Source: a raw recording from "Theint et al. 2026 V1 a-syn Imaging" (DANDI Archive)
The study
Lewy body dementias involve alpha-synuclein aggregates in cortical neurons and impaired visual perception. Thy1-jRGECO1a mice were injected in primary visual cortex (V1) with alpha-synuclein pre-formed fibrils, which seed aggregates, or a control solution, then imaged awake through a cranial window over the following months.

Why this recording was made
It is one of many sampling spontaneous and visually evoked activity. Here the awake, head-fixed mouse faces a black screen, 5 months after injection; the file does not say which injection it got. Upper layers of V1 are imaged. jRGECO1a, a red calcium indicator, brightens in neurons and their processes when they fire; it does not report aggregates. Left: fluorescence. Right: rise above each pixel's 30th percentile in this clip, black 0% to white +60%; faint flickering grain is photon noise. The 59.6 s excerpt has 150 frames, 0.4 s apart, each averaging four raw frames taken at 10 Hz, so fast events are blurred. Pixels are 1.1 µm. Frames were aligned sideways (largest shift 7 raw pixels), but motion in depth remains and bleaching is uncorrected. The clip was not chosen for content and may be uneventful.

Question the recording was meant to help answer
How does cortical alpha-synuclein pathology affect neuronal activity in V1, here without a visual stimulus?

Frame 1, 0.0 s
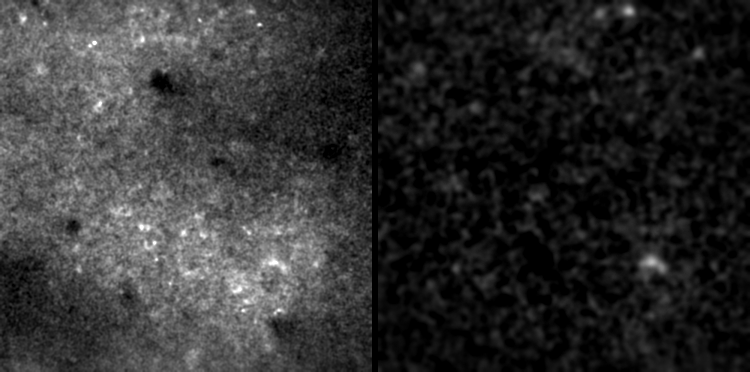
This is a patch of upper-layer visual cortex in an awake mouse, where excitatory neurons sit in a dense felt of dendrites and axons, the neuropil. When a neuron spikes, voltage-gated channels admit calcium, jRGECO1a binds it and brightens, and the signal fades over roughly a second or less as pumps clear the calcium. With only a black screen to see, activity should come mostly from recurrent cortical input, thalamic drive and arousal or movement. The experiment asks whether synuclein aggregates, which in other work disturb synapses and excitability, alter this spontaneous firing; this one clip, its injection unknown, cannot answer that alone.

At the start the network is mostly quiet, with sparse activity. One cell in the brighter neuropil region is clearly raised above its baseline in a crescent, matching a partial ring in the fluorescence, as expected if indicator fills the cytoplasm around a dim nucleus. A few smaller spots near the top are also raised and could be somata or processes. Many bright puncta show no matching rise; they are probably indicator accumulated in lysosomes, common with red sensors, rather than firing cells or aggregates. Dark holes and broad shaded areas are probably blood vessels, which lack indicator and block light.

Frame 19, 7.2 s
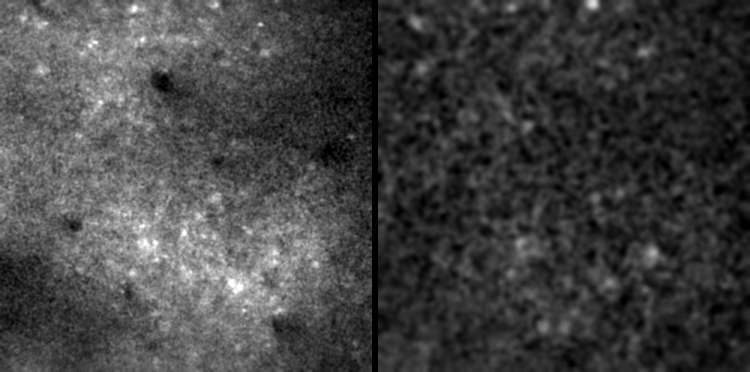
The network fires sparsely and asynchronously: small groups of neurons or processes take turns instead of the whole patch bursting together. The crescent-shaped cell holds its rise through 0.4 s and is near baseline by 0.8–1.2 s, consistent with pumps clearing calcium after brief firing; in other Thy1-jRGECO1a mice the V1 signal halves within roughly 0.1–0.2 s [PMC6181368]. The strongest episode comes at the same site: signal returns at 6.0 s, is brightest at 6.4–6.8 s with a second spot beside it, and has mostly faded by 7.2 s, so this cell or close neighbours probably fire again. A separate source in the same neuropil flashes at 5.6 s. Near the top, one compact source brightens at 3.6 s, weakens by 4.8 s and returns at 6.0 s, as separate bursts would produce, while another stays raised over 4.0–5.2 s, far longer than the indicator's decay, which suggests sustained firing. Many such spots could be dendrites crossing the focal plane, not somata.

A local neuropil rise around a streak at 2.4 s may be dendritic activity. By 7.2 s the whole neuropil has risen to about 10% above baseline, from about 3% at 6.4 s, which could reflect shared synaptic input or arousal; the tissue's fixed texture has only begun to change, so movement in depth is at most part of it. Correcting my first note, at least one bright spot I treated as inert rises at 3.6 s, so it overlaps an active structure.

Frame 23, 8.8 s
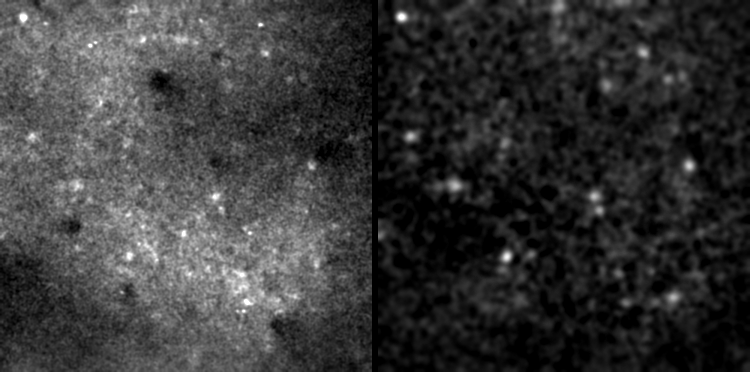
The mouse probably moves or shifts posture here, and two things happen together: its cortex slides through the focal plane, and its neuropil is broadly active. The slide shows in structures that should not fire: the fine texture departs sharply from its usual pattern at 7.6 s and again at 8.4–8.8 s, and inactive puncta dim by about a tenth. Depth does not set the neuropil level, however. Neuropil is already about 10% up at 7.2 s, when the texture is still close to normal, stays high at 7.6 and 8.4 s, and dips across both halves by 8.8 s, more in the lower. Shared synaptic input or arousal that accompanies the movement explains this best, though in other work V1 excitatory cells respond little to running in complete darkness [PMC5030095], so the drive is uncertain.

Compact sources turn over in about a second. One in the upper neuropil and a cluster in the brighter neuropil peak around 8.0 s, then fade as others appear to the side and near the top, reaching the corner by 8.8 s. Many are sharp puncta in the fluorescence too, so lysosomes, dendrites or cell edges entering focus could mimic firing while the tissue is displaced. The rises before 7 s came with stable texture, so they remain good candidates for firing.

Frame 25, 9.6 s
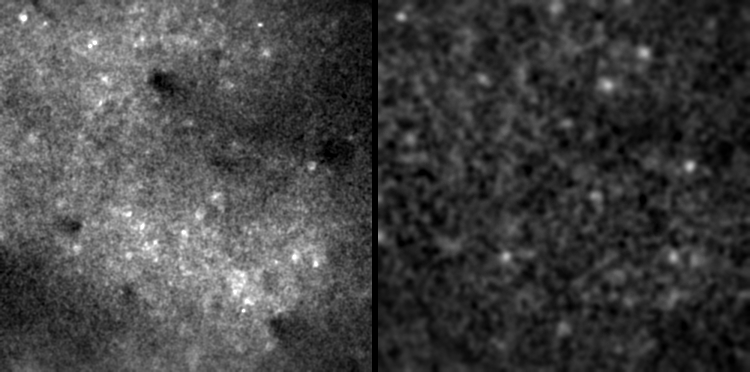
The cortex slides back toward its usual depth while the neuropil becomes broadly active again. The fine texture is still displaced at 9.2 s and close to normal by 9.6 s, and inactive puncta regain most of their brightness. Neuropil rises from about 6% at 8.8–9.2 s to about 10% at 9.6 s, in both halves of the patch. Refocusing alone is a poor explanation, because neuropil was equally high at 8.4 s when the tissue was displaced; shared synaptic input or arousal, perhaps still linked to the movement, fits better.

Single sources are harder to read during the return. The pair in the side neuropil fades through 9.2 s and is nearly gone, while other puncta sharpen in the fluorescence; firing and clearance, or bodies leaving and entering focus, would both do this. A partly ringed outline, probably a soma, becomes clearer in the bright neuropil without an equally strong rise above baseline, so it is more likely in focus than firing. One compact source in the upper neuropil does strengthen through 9.6 s; it could be an active cell or dendrite, but motion could mimic this too.

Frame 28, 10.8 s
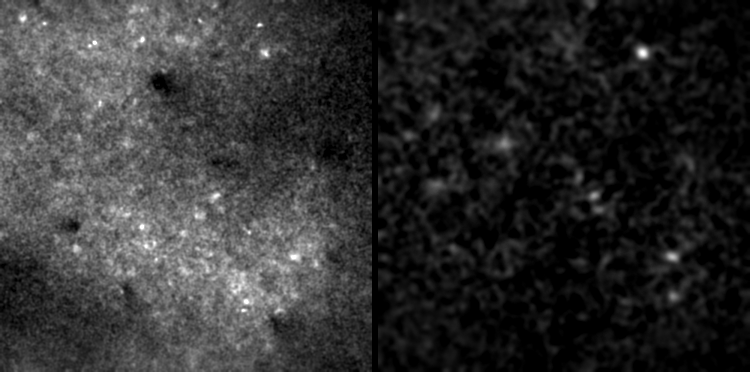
The neuropil's long shared rise ends here. It stays about 10% above baseline through 10.4 s, having been raised since about 7 s, and falls to 3–4% by 10.8 s. Shared synaptic input or arousal ending, with calcium quickly cleared, is the simplest cause: this indicator's signal can halve in under 0.2 s in Thy1 mice [PMC6181368], so a drop within one 0.4 s frame is not too abrupt for calcium. The tissue is displaced or blurred again at 10.4 s, but its texture is near normal at both 10.0 and 10.8 s, between which most of the fall occurs, so depth motion cannot account for it.

Individual sources do not follow that fall. One near the top brightens over 10.0–10.4 s and is gone by 10.8 s, and one in the central neuropil peaks at 10.4 s; both coincide with the displaced frame, so focus may explain part of them. Another near the top becomes strongest at 10.8 s, with the texture normal and its surroundings dimming, and is a better candidate for firing. One side source stays raised throughout, so it is less likely to be a single brief burst. The upper source that strengthened at 9.6 s fades by 10.4 s, which does not settle whether it fired.

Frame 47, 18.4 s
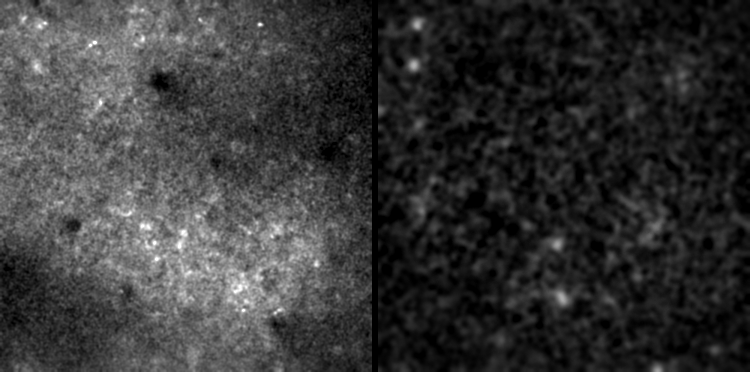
The network stays sparse, with a few cells or processes firing repeatedly rather than the patch firing together. After the shared rise ends, the neuropil sits near baseline at 11.2–11.6 s. The most striking source is in the side neuropil: bright at 12.0 s, 13.6–14.0 s and 15.6–16.4 s, and weaker or absent between, as repeated spiking with calcium clearance would produce. The tissue's fixed texture stays close to its usual pattern, so structures moving through focus are a weaker explanation.

Other sites recur too. The one near the top that was strong at 10.8 s is nearly absent at 12.0 s and raised for much of 14.0–17.2 s. Another in the brighter neuropil is raised at 12.0 and 14.4 s and gone by 16.0 s. One at the tissue edge appears at 14.4 s and holds its brightest level from 17.2 to 18.0 s before fading, which suggests sustained firing; a source in the brighter neuropil is also up over 17.2–18.0 s.

The best dendrite candidate is a streak near the top that stays faintly visible before and after one stretch brightens at 13.2–13.6 s, suggesting local calcium entry. The neuropil is mildly raised at 13.2 and 18.4 s, about 6% across the patch, probably through shared synaptic input.

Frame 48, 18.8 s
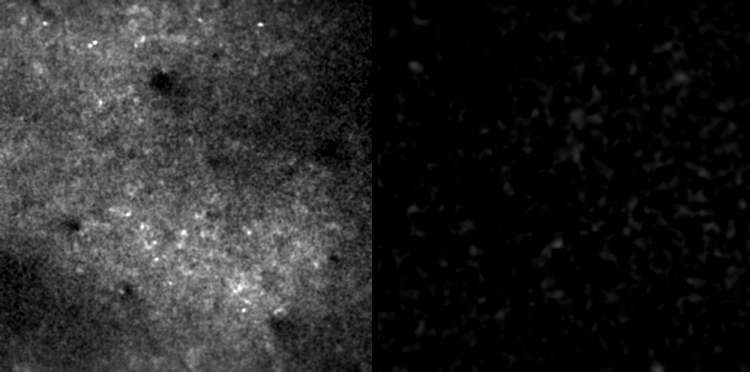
The shared activity in the neuropil stops abruptly here. Neuropil drops from about 6% above baseline to almost none across the whole patch within 0.4 s, and cells and processes throughout the field probably lose a common input at once. With a signal that can halve in under 0.2 s in these mice, calcium clearance can produce so quick a fall. Depth motion is not needed: the fine texture keeps its usual pattern and inactive puncta do not dim, as they did when the tissue was displaced at 8.4–9.2 s. The side vessel-like gap looks weaker mainly because its surroundings have dimmed while its interior barely changes.

The compact sources weaken too. Of two in the bright neuropil, one nearly disappears while the other persists faintly, as does one near the upper corner, so those cells or dendrites are probably still clearing calcium. A single 0.4 s step cannot show how long the quiet lasts.

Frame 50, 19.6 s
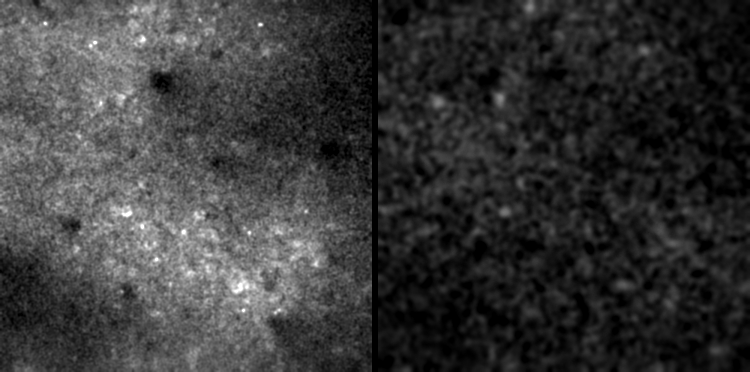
The neuropil stays silent for about half a second and then becomes active again together. Its signal is at or below baseline through 19.2 s and reaches about 6% everywhere by 19.6 s, as shared synaptic input or arousal would produce. The fixed texture and inactive puncta stay normal through the quiet and the recovery, so this is a brief off-and-on of network input rather than the cortex leaving and re-entering focus; the side gap looks sharper simply because the tissue around it brightens.

One source near the top, on the streak I took for a dendrite, brightens at 19.2 s while the neuropil is dimmest, then loses its rise by 19.6 s. With stable texture, brief local calcium entry is the likelier reading, and it shows that one process can be active while the shared input is absent. Two upper-neuropil sources and a ringed, soma-like outline in the brighter neuropil are raised at 19.6 s. That ring was already visible at 19.2 s without a clear rise, as expected for a cell in focus that then starts to fire.

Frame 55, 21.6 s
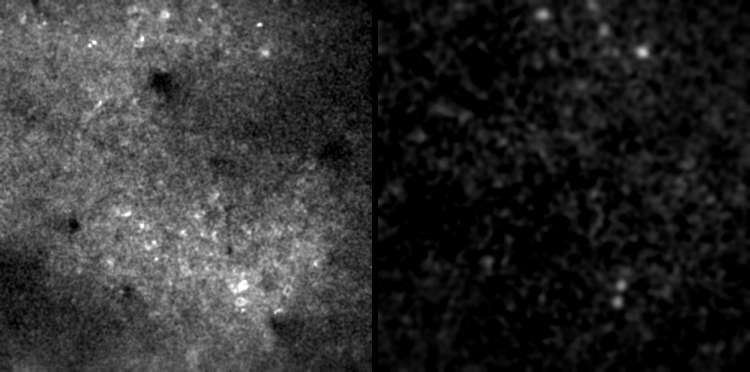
A brief episode of shared activity crosses the network at 20.0 s: the neuropil rises to about 9% and about ten separated sources peak together, as synaptic input or arousal recruiting some cells would produce. The ringed, soma-like outline is faintly raised at 19.6 s, strong at 20.0 s, weaker at 20.4 s and near baseline by 20.8 s, while its shape stays visible. An upper-neuropil source follows the same course, and rise then calcium clearance fits both. The tissue's fixed texture and inactive puncta are normal throughout, so refocusing does not explain the episode.

Sparse turnover follows. A compact source in the dimmer neuropil appears at 20.4 s, peaks at 20.8 s and is gone by 21.2 s. By 21.6 s the neuropil has dimmed to about 3%, yet sources near the top and a pair in the brighter neuropil rise, probably separate cells or dendrites firing on their own. A thin dark line crosses the brighter neuropil in that frame, which could be a small capillary, but a single frame does not establish depth movement.

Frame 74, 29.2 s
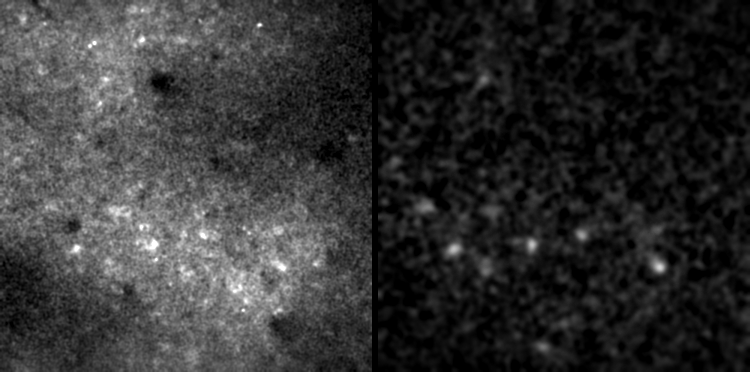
Local groups of cells or processes become active in turn here, after a quieter stretch. Around 22.8–25.6 s only scattered sources rise, and the neuropil is dimmest at 25.2 s, at baseline almost everywhere. A cluster beside the upper vessel is then bright at 26.8 s, a trio in the side neuropil at 28.0 s, and a row across the brighter neuropil at 29.2 s. The trio gives the clearest sign of a process: at 28.4 s a thin straight line, roughly 40 µm long, joins the brightest body to a fainter spot, as calcium in a dendrite or axon would. That body fades by 28.8–29.2 s, as clearance would leave. The tissue's fixed texture stays normal through all three groups, making depth motion a weak explanation. Neighbours rising together could be branches of one neuron or nearby cells sharing input. The successive locations do not show a travelling wave.

Two sites near the top are raised from about 24.8 s into 26.0 s, while the neuropil falls to its lowest and begins to recover. Such long rises, many times the indicator's decay, suggest repeated or sustained firing that does not depend on shared input.

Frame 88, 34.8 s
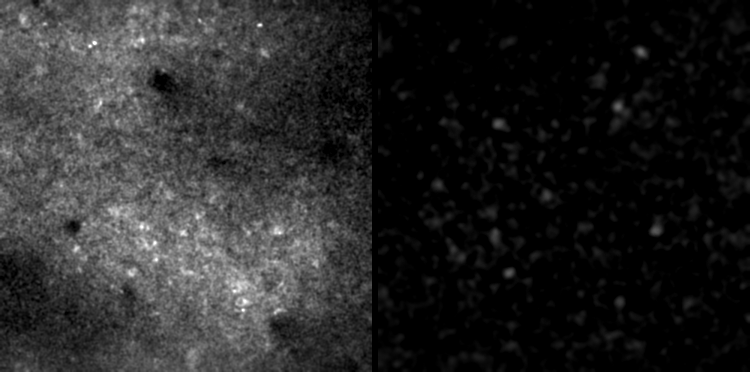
The local activity at 29.2 s ends quickly, and the network settles toward a quieter state with one shared rise on the way. By 30.0 s one source in the row across the brighter neuropil has vanished, but three leave fainter signal at the same sites, two of them having still been strong at 29.6 s, as calcium clearance after firing would. A different source, close to a soma-like ring, is raised at 30.0 s, probably a separate cell or dendrite.

At 31.2 s the neuropil rises to about 6%, most in the lower part, without strong compact sources, which suggests weak shared synaptic input; the fixed texture is unchanged, so a shift in depth is unlikely. A compact source in the brighter neuropil flashes at 31.6 s as that rise is already falling. The neuropil subsides by 32.8 s and stays within 1–2% of baseline, and by 34.8 s only scattered faint spots remain. Slow bleaching could add to the low level, but quieter input is the simpler cause of a decline over one or two seconds.

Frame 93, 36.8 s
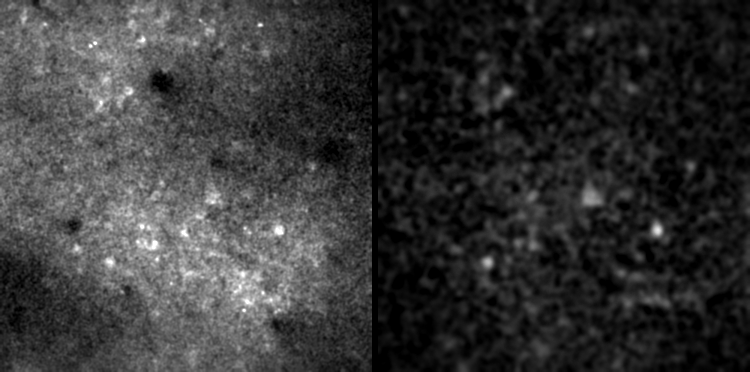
A few cells or processes fire in turn as the network leaves its quiet spell, against only mildly raised neuropil. One site in the brighter neuropil, also active at 17.2–18.0 and 20.0 s, is raised at 35.2 s, weak or lost at 35.6–36.0 s and strongest at 36.8 s, as two short bursts with calcium clearance between would produce. Another there appears at 36.0 s and stays raised, suggesting more sustained firing.

A central source is faint at 36.0 s and compact and bright at 36.4 s; at 36.8 s it weakens while a wider, triangular signal appears about 8 µm away. Two neighbouring structures firing in turn, or calcium spreading into a soma or dendrite base, could do this. The cluster beside the upper vessel rises at 36.4–36.8 s, near the site active at 26.8 s. At 36.8 s a faint elongated row brightens near the soma-like ring, possibly a process seen along its length. The fixed texture stays normal throughout, which favours firing over movement for all of these, though one frame is too little to identify the row.

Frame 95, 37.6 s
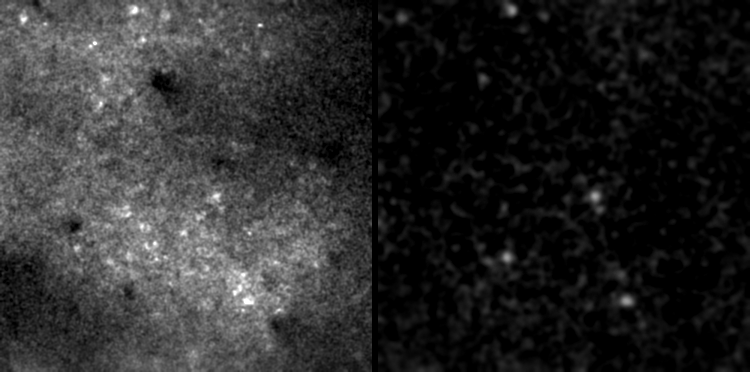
The shared activity fades here while a few structures keep firing. The neuropil falls from about 5% at 36.8 s to 3% at 37.2 s and 2% at 37.6 s, as ending synaptic input would produce. The fixed texture and inactive puncta stay normal, so there is no good sign that the cortex leaves its plane.

One bright source in the brighter neuropil falls to about a third within 0.4 s. That is fast but within reach of calcium clearance, since this signal can halve in under 0.2 s in Thy1 mice [PMC6181368], so the burst seen at 36.8 s probably just ended. Another strengthens at 37.2 s, then is lost as a separate site beside it appears, so two neighbouring cells or branches are probably active in turn. The central triangle narrows to a compact spot with a fainter neighbour by 37.6 s, more like two small structures than calcium filling one soma. The cluster beside the upper vessel fades, which fits clearance after firing. One source in the former lower row strengthens through 37.6 s and is probably a cell or dendrite firing.

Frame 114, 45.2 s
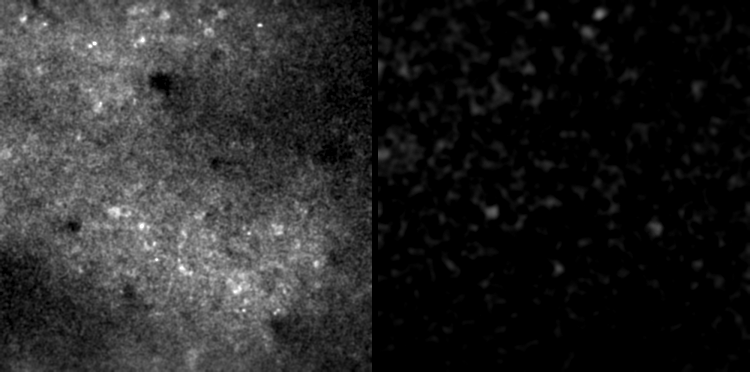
The network stays sparsely active while its neuropil rises and falls twice, probably as weak shared input comes and goes. The four strongest sources at 37.6 s have all lost their rise by 38.8 s, which fits brief firing and clearance. At 38.8 s the neuropil is mildly raised and a diffuse patch brightens in the upper neuropil, as clustered dendrites or shared input might produce. At 39.2 s the recurrent site in the brighter neuropil flashes strongly for one frame.

By 40.0 s the neuropil is at or below baseline almost everywhere while two sources at the top stand out. A third near them is bright at 40.4–40.8 s and nearly gone by 41.2 s. One of the first two comes back much brighter at 44.4–44.8 s, with neuropil mildly raised, and is fading at 45.2 s, as a second burst followed by clearance would do. Recovery of the neuropil by 44.0 s rules out bleaching alone for the dip, and the fixed texture stays normal through it.

The recurrent site is raised again over 41.2–42.4 s and at 43.2 s, faint at 43.6–45.2 s, so its firing does not wait for high neuropil. A source in the side neuropil rises at 44.0–44.4 s. At 45.2 s the neuropil has dimmed to about 1%, slightly higher in the upper half.

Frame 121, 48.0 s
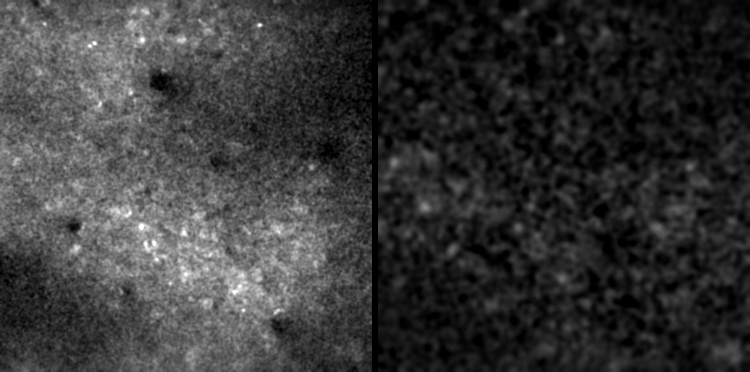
Two neighbouring structures in the brighter neuropil fire briefly here, with little else active around them. The source faint at 45.2 s peaks and widens at 45.6 s, becomes a weaker pair at 46.0 s and is lost by 46.4 s, as spiking and calcium clearance would produce. The neuropil rises only weakly and the fixed texture stays within its usual range, which favours firing. The pair could be neighbouring somata or processes sharing input, or parts of one neuron.

A different source in that neuropil is raised from 46.4 to 47.2 s and gone at 47.6 s, when signal falls to baseline or below nearly everywhere. By 48.0 s the neuropil has risen to about 6% across the patch, slightly more in the lower half. So fast a silence and return looks abrupt, but the tissue stays in register through both, so shared synaptic input or arousal switching off and on is the likelier cause. A ringed, soma-like outline is clearer at 48.0 s without a strong rise of its own, so it is probably not firing strongly.

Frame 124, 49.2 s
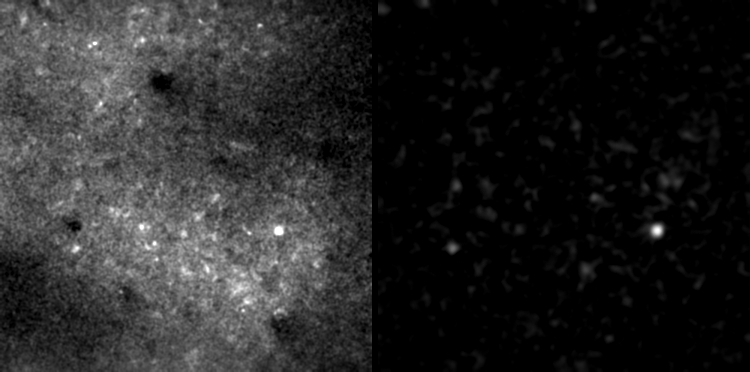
The neuropil's shared rise continues to about 8% at 48.4 s and then collapses to below 1% by 49.2 s, while one structure in the brighter neuropil strengthens against that fall. Synaptic input or arousal probably underlies the rise, which is strongest in the side and lower neuropil, and its end the drop. The fixed texture stays normal and clearance is quick enough, so movement in depth is not needed.

The strengthening source is at the site that fired repeatedly between 35 and 43 s. It is faint at 48.4 s and compact and very bright by 48.8–49.2 s, as accumulating calcium during sustained firing would produce. It is filled rather than ringed, so it need not be a soma. Its independence from the neuropil shows that this cell or process has its own drive, or intrinsic bursting, while the shared input falls away.

In the side neuropil, a source brightens at 48.4 s, widens at 48.8 s and is nearly gone by 49.2 s; brief firing of a cell or dendrite is plausible. A source at the lower edge stands out only at 48.4 s, too briefly to interpret.

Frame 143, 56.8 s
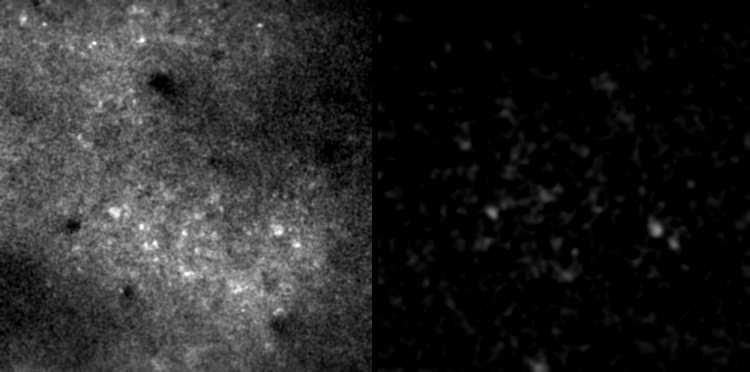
A few structures in the brighter neuropil fire repeatedly here, separated by quiet spells. The very bright source at 49.2 s is still strong at 49.6 s, loses its rise by 50.4 s, returns at the same site at 52.4–52.8 s, is only a faint smear at 54.4 s and rises again, weaker and wider, at 56.8 s. Short bursts with calcium clearance between would do this. The site is active with neuropil both dim and mildly raised and with the tissue in register, which favours firing. The wider outline at 56.8 s includes a second spot beside it, perhaps a neighbour.

Nearer the small side vessel, the two neighbouring sites active at 45.6–46.0 s fire apart: one at 52.0 s and the other at 53.2 s, so they are probably separate cells or branches rather than one unit. At 52.8 s a third source brightens near the main one. One of the row is raised again with the main source at 56.8 s, but not at 49.2 s, so they may share input at times.

The neuropil rises to about 3–4% at 50.4–50.8 s without strong sources, falls to its lowest level so far at 51.2 s and recovers by 52.0 s. Weak shared input switching off and on could explain this.

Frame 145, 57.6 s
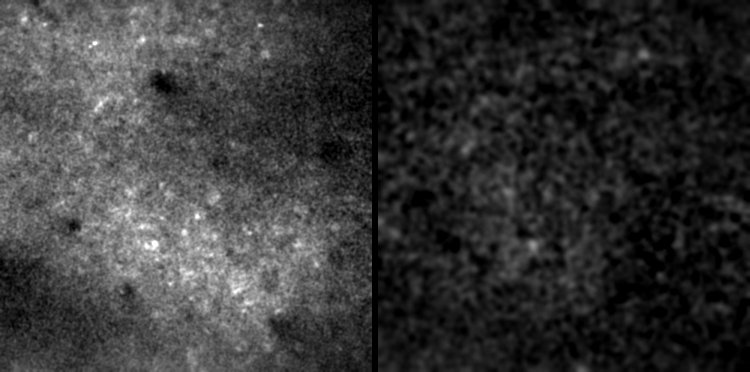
One local burst ends as shared activity begins. The main source in the brighter neuropil strengthens and becomes more compact at 57.2 s while its neighbour drops out, and by 57.6 s it is almost gone. A loss within 0.4 s is compatible with calcium clearance, because this signal can halve in under 0.2 s in Thy1 mice [PMC6181368], so the cell or process probably just stopped firing. The source nearer the small side vessel weakens at 57.2 s before its rise is lost, and a source in the upper neuropil brightens at 57.2 s and leaves a fainter signal, both as brief bursts would.

As these fade, the neuropil rises to about 6% by 57.6 s, less around the lost main source and in the side of the patch where it lies. Shared synaptic input or arousal that differs between parts of the patch would do this. The fixed texture is still near normal, so depth movement is a weaker explanation, although a small tilt cannot be excluded. Local burst and shared rise falling in sequence again suggest that this site is not simply following the neuropil.

